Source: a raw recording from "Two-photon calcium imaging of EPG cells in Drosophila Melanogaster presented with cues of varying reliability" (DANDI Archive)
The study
The authors image EPG (head-direction, or compass) neurons in head-fixed Drosophila walking on an air-supported ball, with a visual stripe and/or wind as direction cues, and ask how cue reliability shapes the head-direction signal and how cues are combined and learned.

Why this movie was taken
It is one of many recordings across flies and cue conditions, not chosen for its content. Adult female fly 36 (60D05/GCaMP7f) has wind as its only direction cue, in closed loop (it moves with the fly's turns), after a block pairing stripe and wind. GCaMP7f brightens with calcium. The protocerebral bridge runs across the frame; each half maps the full circle of directions. Top: fluorescence, mean of 12 planes. Bottom: rise above each pixel's 20th percentile in this clip; leftover brain movement also shows there. 183 frames, 0 to 59.48 s, about 0.33 s apart, each averaging three volumes; rotated, motion-corrected, smoothed. Averaging hides depth and fast changes; no bleaching correction; scale not recorded. Recorded heading, sampled every 1.5 s (cumulative degrees): near 0 until 4.5 s; varies between 2 and 67 from 6 to 13.5 s; about 20 from 15 to 36 s; rises to 70 by 45 s; near 0 from 48 to 54 s; then small turns.

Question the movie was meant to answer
Where along the bridge is EPG activity over time, and does it change with the fly's heading when wind is the only cue?

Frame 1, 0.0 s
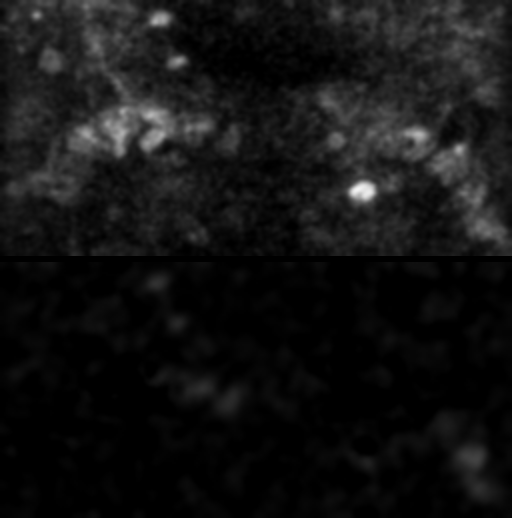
EPG neurons are the fly's compass cells. Each takes input in one wedge of the ellipsoid body, a ring deeper in the brain and outside this view, and sends an axon to one glomerulus of the protocerebral bridge. In other work, recurrent excitation and broad inhibition keep one bump of activity on the ring, turning signals shift it, and ring neurons carrying visual or wind information anchor it to the world. Because each half of the bridge repeats the full circle, one heading should appear as two bumps, one per half, moving in the same direction. Here the stripe is gone, and the test is whether wind alone keeps the bumps tied to heading.

The compass is weakly active now, with heading near 0. GCaMP7f is modestly above baseline in the innermost glomeruli of one half and the outer glomeruli of the other, the paired arrangement expected for a single heading. The glomeruli that look brightest in raw fluorescence show little rise, so their brightness probably reflects expression or baseline calcium. The compact spots off the bridge are probably EPG cell bodies; the brightest shows no rise, while two others rise slightly, through activity or residual motion. One frame cannot show whether wind is holding the bumps.

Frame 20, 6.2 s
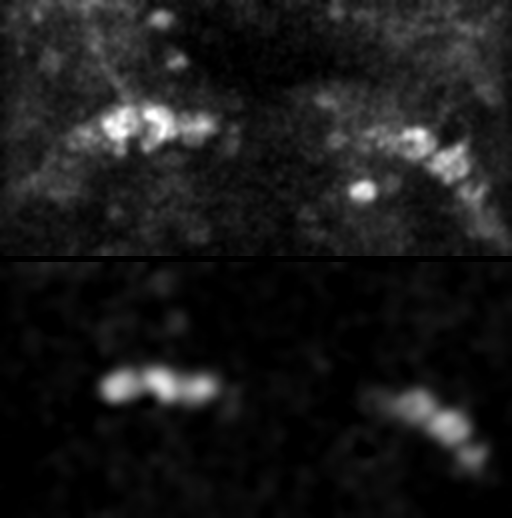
The compass switches from a quiet, stationary state to a strong one as the fly begins to turn. Through 5.2 s the EPG activity only flickers in the same paired glomeruli, consistent with a heading still near 0. By 6.2 s GCaMP7f rises sharply across about three neighbouring glomeruli in each half, while the cell bodies off the bridge barely change, so this is not a general brightening or a focus shift.

Both bumps also move the same way along the bridge, by about one and a third glomeruli, mostly between 5.6 and 5.9 s: away from the midline in one half, toward it in the other. That is expected if one bump rotates on the ring. Yet the shift, perhaps 50 to 60 degrees, exceeds the recorded heading change, which reaches only 9 degrees at 6.0 s. Either a brief turn fell between samples, or the quiet compass sat at a wrong angle and was corrected as drive returned. In other work, EPG bump amplitude varies with turning speed (PMC5440168), so self-motion input probably drives the gain. Wind moves with the fly, so its contribution cannot be separated here. Averaging three volumes may widen a moving bump.

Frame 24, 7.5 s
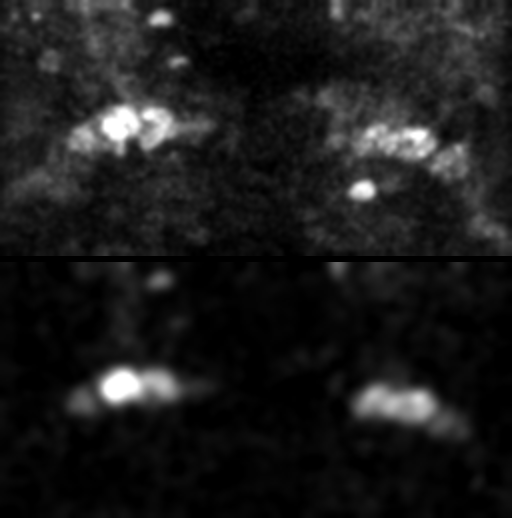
The compass keeps rotating the same way, by nearly one more glomerulus, as activity passes between neighbouring EPG groups. In one half of the bridge the innermost active glomerulus fades, the peak settles about one glomerulus farther out, and an outer neighbour starts to light. In the other half the outer glomeruli dim while one nearer the midline joins. Most of this happens after 6.9 s. Gain at the leading edge with loss at the trailing edge is a moving bump, not a brightness change; slight brain movement could brighten a cell body, but not produce this matched pattern.

One glomerulus spans about 45 degrees, so the step fits the recorded heading, which rises from 9 degrees at 6.0 s to 46 at 7.5 s. In other work, turning excites PEN neurons in one half of the bridge more than the other; their offset projections push the bump around the ring (PMC5440168), and inhibition silences the trailing side. That probably happens here, with GCaMP7f decay prolonging the fade. Wind could contribute too.

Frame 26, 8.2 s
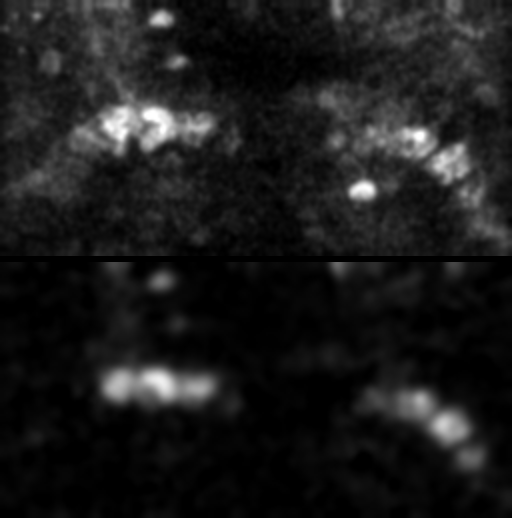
The compass reverses, and it does so as a brief, fast rotation. The EPG bumps barely move until 7.8 s, then both step back by roughly 0.6 to 0.8 of a glomerulus by 8.2 s: toward the midline in one half of the bridge, where the inner glomerulus relights and the outer neighbour goes dark, and outward in the other, where two outer groups brighten as the inner one dims. The pattern is again close to that at 6.2 s. Gain at the new leading edge rules out calcium decay alone, so the PEN imbalance has probably switched sides.

That is roughly 30 degrees in a third of a second, plausible for a quick turn. Its direction fits recorded heading, which goes from 46 degrees at 7.5 s back to 2 by 9.0 s. Both the forward step and this return therefore follow the fly's turns, although wind and self-motion predict the same movement.

Peak GCaMP7f falls in the half that was brightest, and activity there spreads more evenly over three glomeruli. This probably reflects averaging across a moving bump, plus slow calcium decay behind it, rather than weaker drive.

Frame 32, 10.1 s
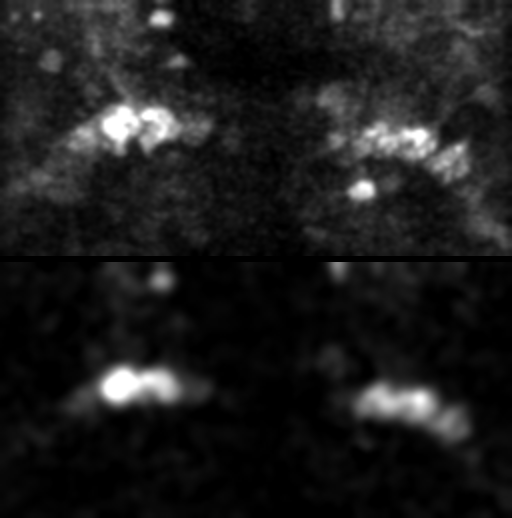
The compass completes its backward swing, then turns forward again to near its 7.5 s position. By 8.8 s both EPG bumps have slipped back about another 0.6 of a glomerulus: toward the midline in one half, where the outermost active glomerulus goes dark, and outward in the other. They pass forward through the earlier pattern at 9.2 s, and by 9.5 s have advanced about one glomerulus. After that they only creep forward. The halves stay matched in both directions, so one bump probably rotates both ways on the ring, with the PEN imbalance switching sides as the fly turns left or right.

The turning point comes as recorded heading passes its low of 2 degrees at 9.0 s, and the forward swing fits the rise to 47 by 10.5 s. The swing of 50 to 60 degrees is near the recorded change, so slip is not needed here, though wind cannot be told from self-motion.

GCaMP7f then strengthens in both halves as the bump settles, most in one glomerulus. Yet it was weaker at 8.5 to 8.8 s, when the bump also moved little, so averaging across motion does not fully explain the earlier dip; drive or expression probably differs too.

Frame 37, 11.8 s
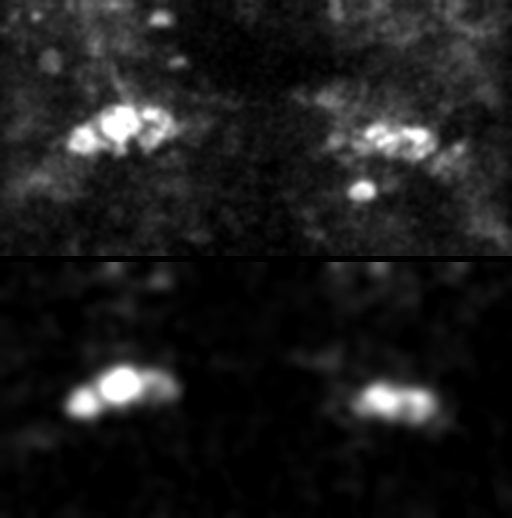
The compass drifts slowly forward, by roughly half a glomerulus over 1.6 s, unlike the faster steps before. The peak stays put in one half of the bridge, but its weight shifts: the outer neighbour goes from weakly active to strongly lit, mostly after 11.1 s, while the neighbour nearer the midline dims. In the other half the outermost glomerulus loses its rise and the peak passes to the next active glomerulus toward the midline. The matched changes again point to one rotating bump.

EPG groups therefore trade activity gradually, so the bump can probably rest between glomeruli and encode angles finer than 45 degrees. Recorded heading climbs from 47 degrees at 10.5 s to 67 at 12.0 s, about the 20 to 25 degrees this shift implies, so a slow turn with a weak PEN imbalance is the simplest reading. Activity stays strong throughout, although the brightest glomerulus is clipped, which hides changes at the peak.

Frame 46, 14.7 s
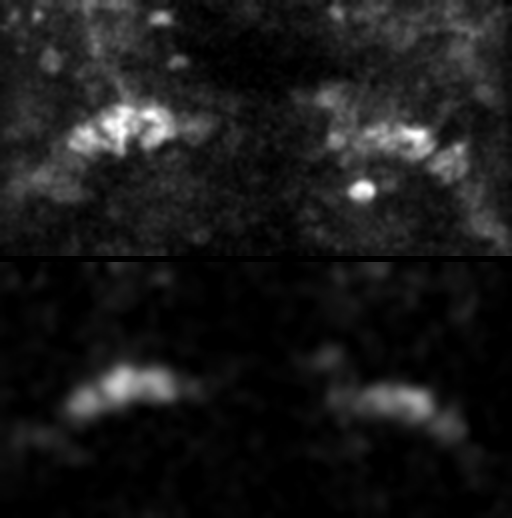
The compass completes its slow forward drift, swings back as the fly turns back, and loses strength. Until 13.1 s the outer EPG group in one half of the bridge strengthens to match its neighbour while the one nearer the midline goes dark, and in the other half a glomerulus closer to the midline joins. By 13.7 s the drift has reversed. By 14.4 s the silenced inner group is active again in the first half and an outer one lights in the other, a return of roughly 0.6 of a glomerulus, or 25 degrees. That fits recorded heading falling from 67 degrees at 12.0 s through 54 at 13.5 s to 20 at 15.0 s, with the bump trailing the turn somewhat.

GCaMP7f falls in both halves after 13.4 s and spreads thinly over about four glomeruli. Lingering calcium behind the bump could widen it, but not light new groups. The fall begins while the fly is still turning, so strength does not follow turning alone; walking drive, and with it recurrent excitation and inhibition, may be weakening. Wind could have guided the backward swing, but self-motion predicts it equally well.

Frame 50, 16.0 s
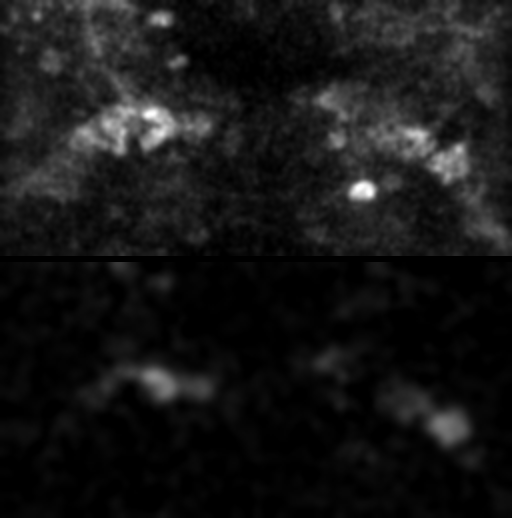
The compass rotates backward about one more glomerulus while losing strength, and ends close to its 6.2 s position, still about one and a half glomeruli ahead of the quiet start. The EPG groups hold their places through 15.0 s, then dim together by 15.4 s. Mostly by 15.7 s, the outer two active glomeruli in one half fade, leaving the peak in their inner neighbour, with a weaker group lighting closer to the midline. In the other half activity passes outward to a glomerulus that brightens as its inner neighbours fade. New gain at the leading edge rules out calcium decay alone.

The end position suits a heading of 20 degrees if the active compass, rather than the quiet start, sets the reference, because the bump lay here when heading was near 10 at 6.2 s. Yet this shift comes after sampled heading has already reached 20 at 15.0 s. A bump trailing the turn, a brief missed turn, late correction by wind input, or drift of a weakly driven bump could each explain it. The dimmer bump probably reflects falling self-motion drive, with inhibition still silencing the trailing side.

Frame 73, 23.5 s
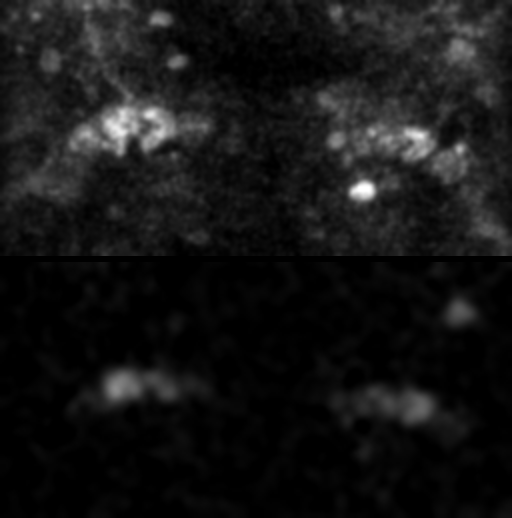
The compass drifts, falls nearly silent, then re-forms one bump, all while sampled heading stays near 20 degrees. After a small further step back until 16.3 s, EPG activity weakens and by 19.6 s has moved forward more than one glomerulus, outward in one half of the bridge and toward the midline in the other. By 20.9 s GCaMP7f is near its low baseline in both halves, although the neuropil remains visible in raw fluorescence. What flickers remain, at 20.6 and 21.9 s, lie in inner groups of one half and outer groups of the other, about two and a half glomeruli behind and close to the quiet pattern at the start. Faint activity back in the forward groups at 22.2 s grows by 23.5 s into matched bumps, slightly back from 19.6 s but nearly one glomerulus ahead of 16.0 s.

The fly is probably pausing, with little self-motion drive. In other work, the compass representation persists in flies standing in darkness (PMC9477501); here the wandering remnants suggest a weakly held position, or noise in a nearly silent network. Movement without sampled turning favours drift. One probable cell body stays raised throughout the silence, so it probably reflects a small tissue shift or another cell rather than the bump.

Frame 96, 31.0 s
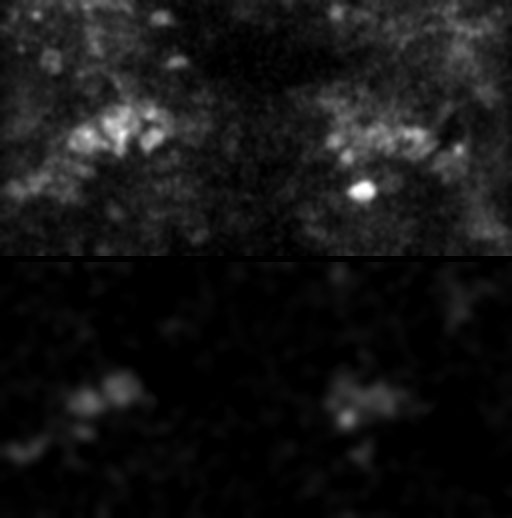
The compass flickers out, then re-forms about one glomerulus farther forward, although sampled heading stays near 20 degrees. The EPG bumps shrink by 24.8 s, recover briefly in the same matched groups at 25.8 s, and are near baseline from 26.1 to 28.1 s. Weak activity returns at 28.4 s. By 29.7 s GCaMP7f is moderate, under half its earlier peaks, in the next outer glomerulus of one half and has shifted toward the midline in the other. By 31.0 s the first half spreads almost equally over two glomeruli, so the bump may settle slightly back.

The recovery in place at 25.8 s suggests that position survives a dip of about a second, but the longer silence loses it. If wind firmly anchored the bump, both re-formations at one heading should match. Their difference suggests weak anchoring or drift of a barely active memory, though a brief unsampled turn is possible. Walking without turning may have partly restored the drive.

The probable cell body that stayed raised begins to fade by 27.5 s, before the bump returns, supporting its independence. Slow tissue movement in depth may cause this, and perhaps the compact new signals at the far outer end and just below the inner glomeruli.

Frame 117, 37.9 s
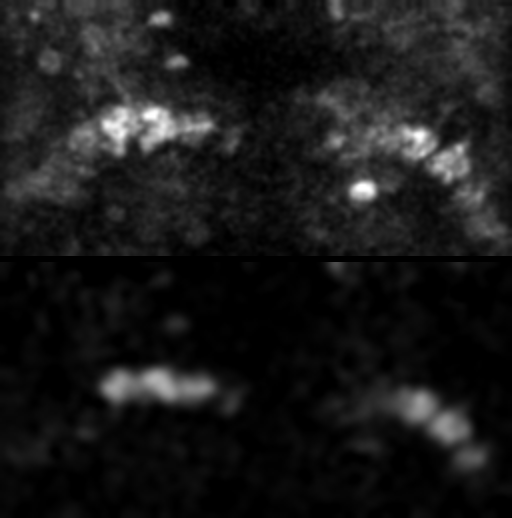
The compass falls silent for its third pause, then switches on strongly and rotates back as recorded heading begins to leave its plateau near 20 degrees. The EPG bumps dim nearly in place through 32.0 s, leave only a faint trace by 33.3 to 34.0 s and are near baseline until 36.6 s. Weak activity returns by 37.3 s only about half a glomerulus behind its 31.0 s position. As it brightens, both bumps spread and sweep back more than one further glomerulus, toward the midline in one half and outward in the other. By 37.9 s GCaMP7f is high across about three glomeruli in each half, while the brightest cell body barely changes. Self-motion probably restored excitation around the ring, and inhibition confines it to one bump.

The total retreat of one and a half to two glomeruli undoes the forward drift and puts the bump where it lay at 16.0 s, also with heading near 20. Recorded heading changes by only about 5 degrees, so this looks like a correction, as expected if wind re-anchors a drifted compass once drive returns. A rapid turn between samples could do the same.

The compact extra signals also fade, but one lingers below the inner glomeruli after the bump has gone, so they remain a poor guide to EPG activity.

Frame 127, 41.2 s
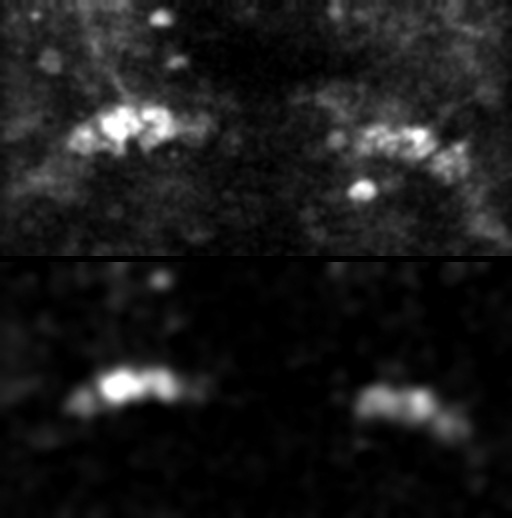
The compass rotates back and forth under strong drive, then commits to a forward swing. By 38.6 s both EPG bumps shift about half a glomerulus forward, outward in one half of the bridge and toward the midline in the other. By 39.9 s they have swung back past their 37.9 s position. They then advance by roughly one and a quarter glomeruli until 41.2 s, when a new outer group lights in the first half as its innermost group fades, and the other half's outermost group nearly falls silent while its neighbour stays on.

The fly is probably turning in alternating directions, with the PEN imbalance switching sides. The net forward shift, about 0.6 to 0.8 of a glomerulus, has the direction expected for recorded heading climbing toward 70 degrees. The backward swing does not: heading reads 16, 27 and 50 at 37.5, 39.0 and 40.5 s, so the compass lagged by perhaps half a glomerulus or followed a turn between samples, then caught up. Self-motion alone could produce this, so wind tracking remains unproven.

This restless bump weakens my re-anchoring argument at 37.9 s, because that position was a snapshot within ongoing swings.

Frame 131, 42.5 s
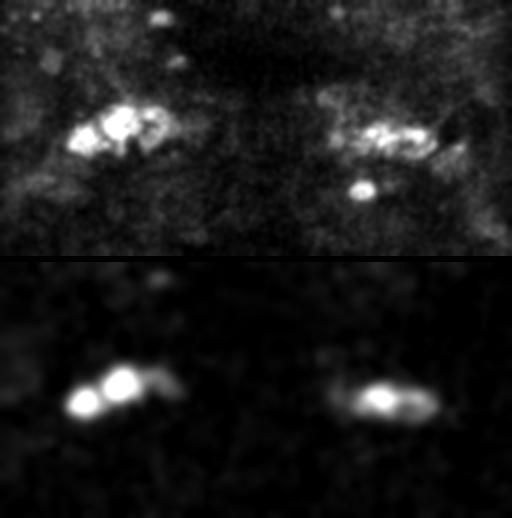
The compass pauses, then rotates forward again under strong drive. Through 41.8 s the EPG bumps hold or slip slightly back: in one half of the bridge the outer group dims a little, and in the other the group at the bump's outer edge brightens. Between 41.8 and 42.5 s both advance by most of a glomerulus. The first half's outer group rises to match its neighbour while the inner group fades. In the other half the outer edge falls silent, the peak passes toward the midline, and a faint group joins there.

About 30 degrees in under a second suggests a brief turn, probably through the PEN imbalance, and its direction fits heading climbing toward 70 degrees. The forward shift since 37.9 s now totals about one and a third glomeruli, roughly compatible with that climb. Self-motion and wind predict the same direction, so neither can be singled out.

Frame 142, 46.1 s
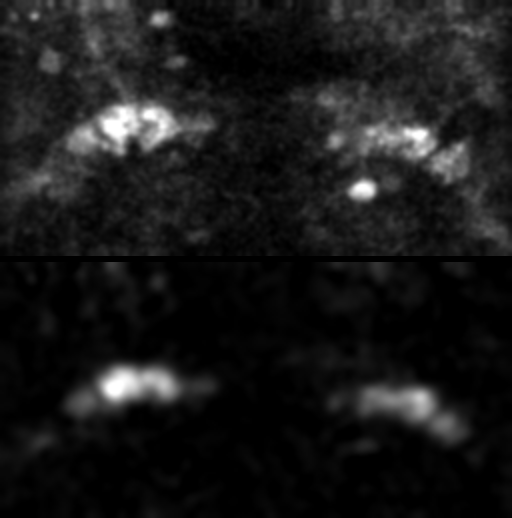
The compass swings forward, back, forward and back again, probably following alternating turns. By 43.1 s the EPG bumps edge forward, silencing the inner group in one half of the bridge. They then slip back by about 0.4 of a glomerulus until 44.4 s: the inner group returns as the outer dims, and the other half's outermost group faintly lights. They recover to almost the 43.1 s position by 45.1 to 45.4 s.

By 46.1 s both retreat about 0.6 of a glomerulus, perhaps 25 degrees. The first half's outer group falls by two thirds while its inner group strengthens, and the other half's outermost group switches on. This gain at the new leading edge means active rotation, probably with the PEN imbalance reversed, rather than calcium decay. Peak GCaMP7f drops too, perhaps from averaging across motion or weaker drive.

The forward position at 45.4 s fits heading near 70 degrees, and the retreat fits the start of its return toward 0. The small dip at 44.4 s, while sampled heading holds near 68 to 70, needs an unsampled turn or drift. Wind and self-motion remain inseparable.

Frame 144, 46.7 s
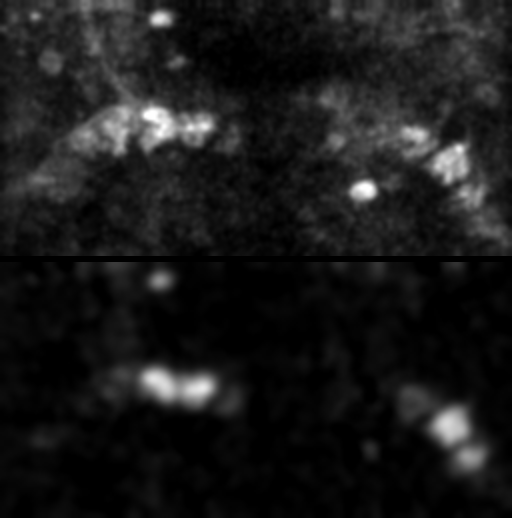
The compass keeps rotating backward, now in one sustained swing, as expected if the fly is turning back toward a heading near 0. Both EPG bumps retreat roughly 0.6 of a glomerulus by 46.4 s and as much again by 46.7 s. In one half of the bridge the former peak almost fades while activity passes to two groups nearer the midline; in the other it moves outward and the next outer group switches on. With the preceding step, the retreat totals nearly two glomeruli, or about 80 degrees, roughly matching the recorded fall from 70 at 45.0 s through 21 at 46.5 s to 1 at 48.0 s.

The bump is strong and narrow while moving, and one half brightens, which weakens my suggestion of falling drive. The PEN imbalance probably stays reversed.

The bumps again occupy inner groups in one half and outer groups in the other, as at the start near heading 0 but still about one glomerulus short of that weak pattern. That favours tracking despite earlier drift, but self-motion alone could suffice. One probable cell body brightens in step, while the brightest stays flat, so it may belong to a newly recruited EPG neuron.

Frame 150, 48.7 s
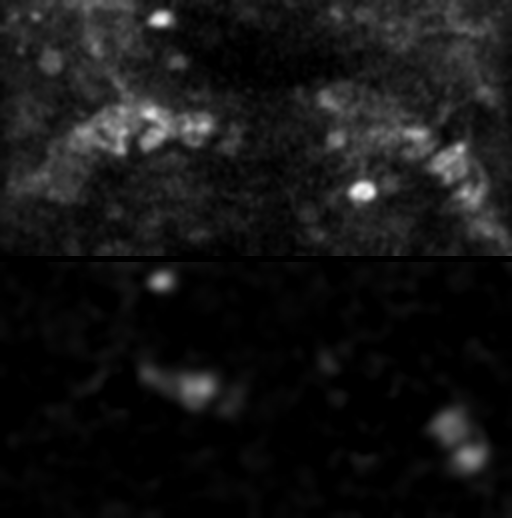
The compass stops its backward swing and loses strength, as expected when turning subsides and heading settles near 0. The main EPG groups stay in place and strong through 47.4 s. From 47.1 to 48.0 s weak activity flanks them on the forward side in both halves, outward in one and toward the midline in the other, while the peaks dim after 47.4 s. This may be a small forward swing, or looser inhibition as drive falls.

By 48.7 s those flanking groups go dark and the former peaks have faded most. Activity remains mainly in an inner group of one half and the outer two of the other, a net backward shift of perhaps half a glomerulus. The leading groups hold or dim rather than gain, so unequal calcium decay could mimic this last shift.

The pattern now lies about half a glomerulus ahead of the start near heading 0, modestly supporting tracking, although self-motion alone could suffice. The probable cell body stays bright while the inner group it rose with is still the most active in its half, so the link to an EPG neuron survives, with calcium probably clearing more slowly from the soma.

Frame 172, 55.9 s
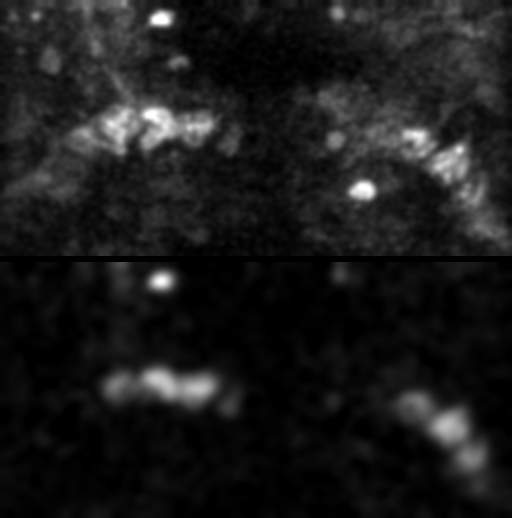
The compass runs down, nearly loses its bump, then rebuilds it close to the same place. With heading near 0, the EPG bumps fade in place until 51.0 s, and a brief partial recovery at 52.3 s lights the same groups. That suggests subthreshold or weak firing held the position, or wind kept restoring it. By 53.6 s only a faint smear over several glomeruli remains in each half, too weak to locate a heading.

The bump re-forms slightly ahead at 53.9 to 54.3 s, then moves back about 0.7 of a glomerulus as it strengthens, reaching its old 49 to 50 s position by 54.9 to 55.2 s: toward the midline in one half, where the innermost group lights strongly, and outward in the other. By 55.9 s it has advanced about 0.8 of a glomerulus. The back-and-forth has the direction of the small recorded turns, -3 degrees at 54.0 s and 7 at 55.5 s, but is larger. Self-motion probably restored the drive.

So silence does not always displace the bump. The probable cell body brightens at 54.9 s, about half a second after the inner groups it accompanied before, either because somatic calcium is slow or because the tissue moved slightly.

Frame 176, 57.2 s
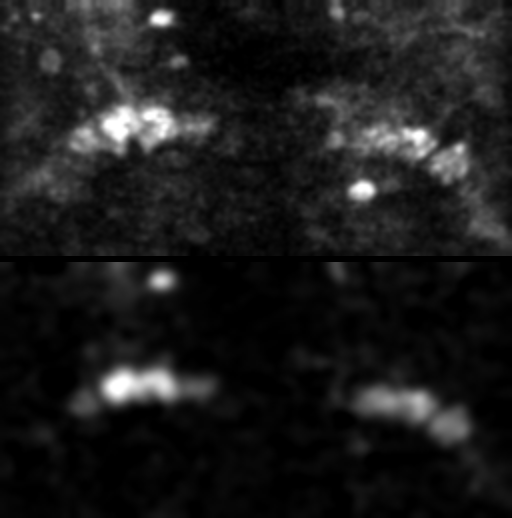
The compass rotates forward smoothly by most of a glomerulus, with activity handed gradually between EPG neighbours rather than jumping. In one half of the bridge the outer group strengthens steadily until it leads, the groups nearest the midline fade, and by 57.2 s a faint new outer group switches on. In the other half the outermost group falls nearly silent while one closer to the midline, already faintly active at 56.2 s, grows, and the peak moves toward it by 56.9 s. GCaMP7f stays strong, so drive is sustained, and the matched recruitment means one bump is turning, probably under a modest, steady PEN imbalance.

At about 30 to 40 degrees in 1.3 s, this could be a slow turn, and its direction fits heading rising from 7 degrees at 55.5 s to 19 at 57.0 s. But the forward movement since 48.7 s now totals about one and a half glomeruli, perhaps 60 degrees, against a recorded rise of about 19. Unless a larger turn was missed, the compass is probably drifting or overreading self-motion, with wind holding it only loosely.

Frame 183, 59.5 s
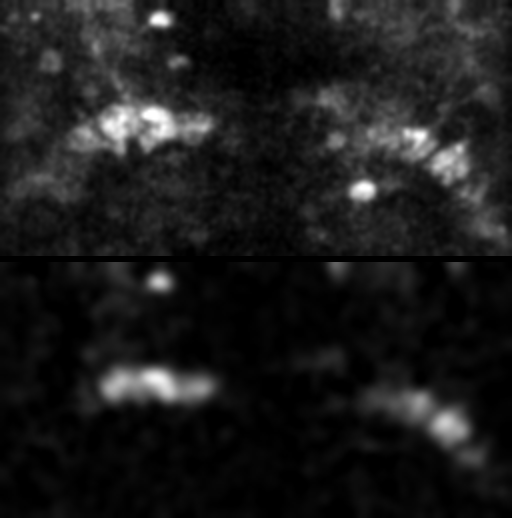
The compass finishes its forward swing, then turns back, again as one bump moving in both halves of the bridge. Until 57.8 s GCaMP7f concentrates in the outer EPG groups of one half as its inner group fades, while in the other the weight moves toward the midline. The bump begins slipping back at 58.2 s and by 58.8 s has retreated about 0.6 of a glomerulus: the inner group is active again, and an outermost group lights in the other half. Small rocking follows, ending 0.3 to 0.5 of a glomerulus behind 57.2 s. Recruitment at the new leading edge points to a reversed PEN imbalance rather than calcium decay, and the direction fits heading falling from 19 degrees at 57.0 s to 4 at 58.5 s. Peak activity also falls, so drive may be easing.

This return weakens my argument for lasting drift at 57.2 s; alternating small turns explain part of the excursion. Over the clip, the bump follows recorded heading well while it is strong, about one glomerulus per 40 degrees, and departs from it mainly while it is weak or just re-forming. That suggests anchoring that needs drive, but wind's contribution stays unproven.

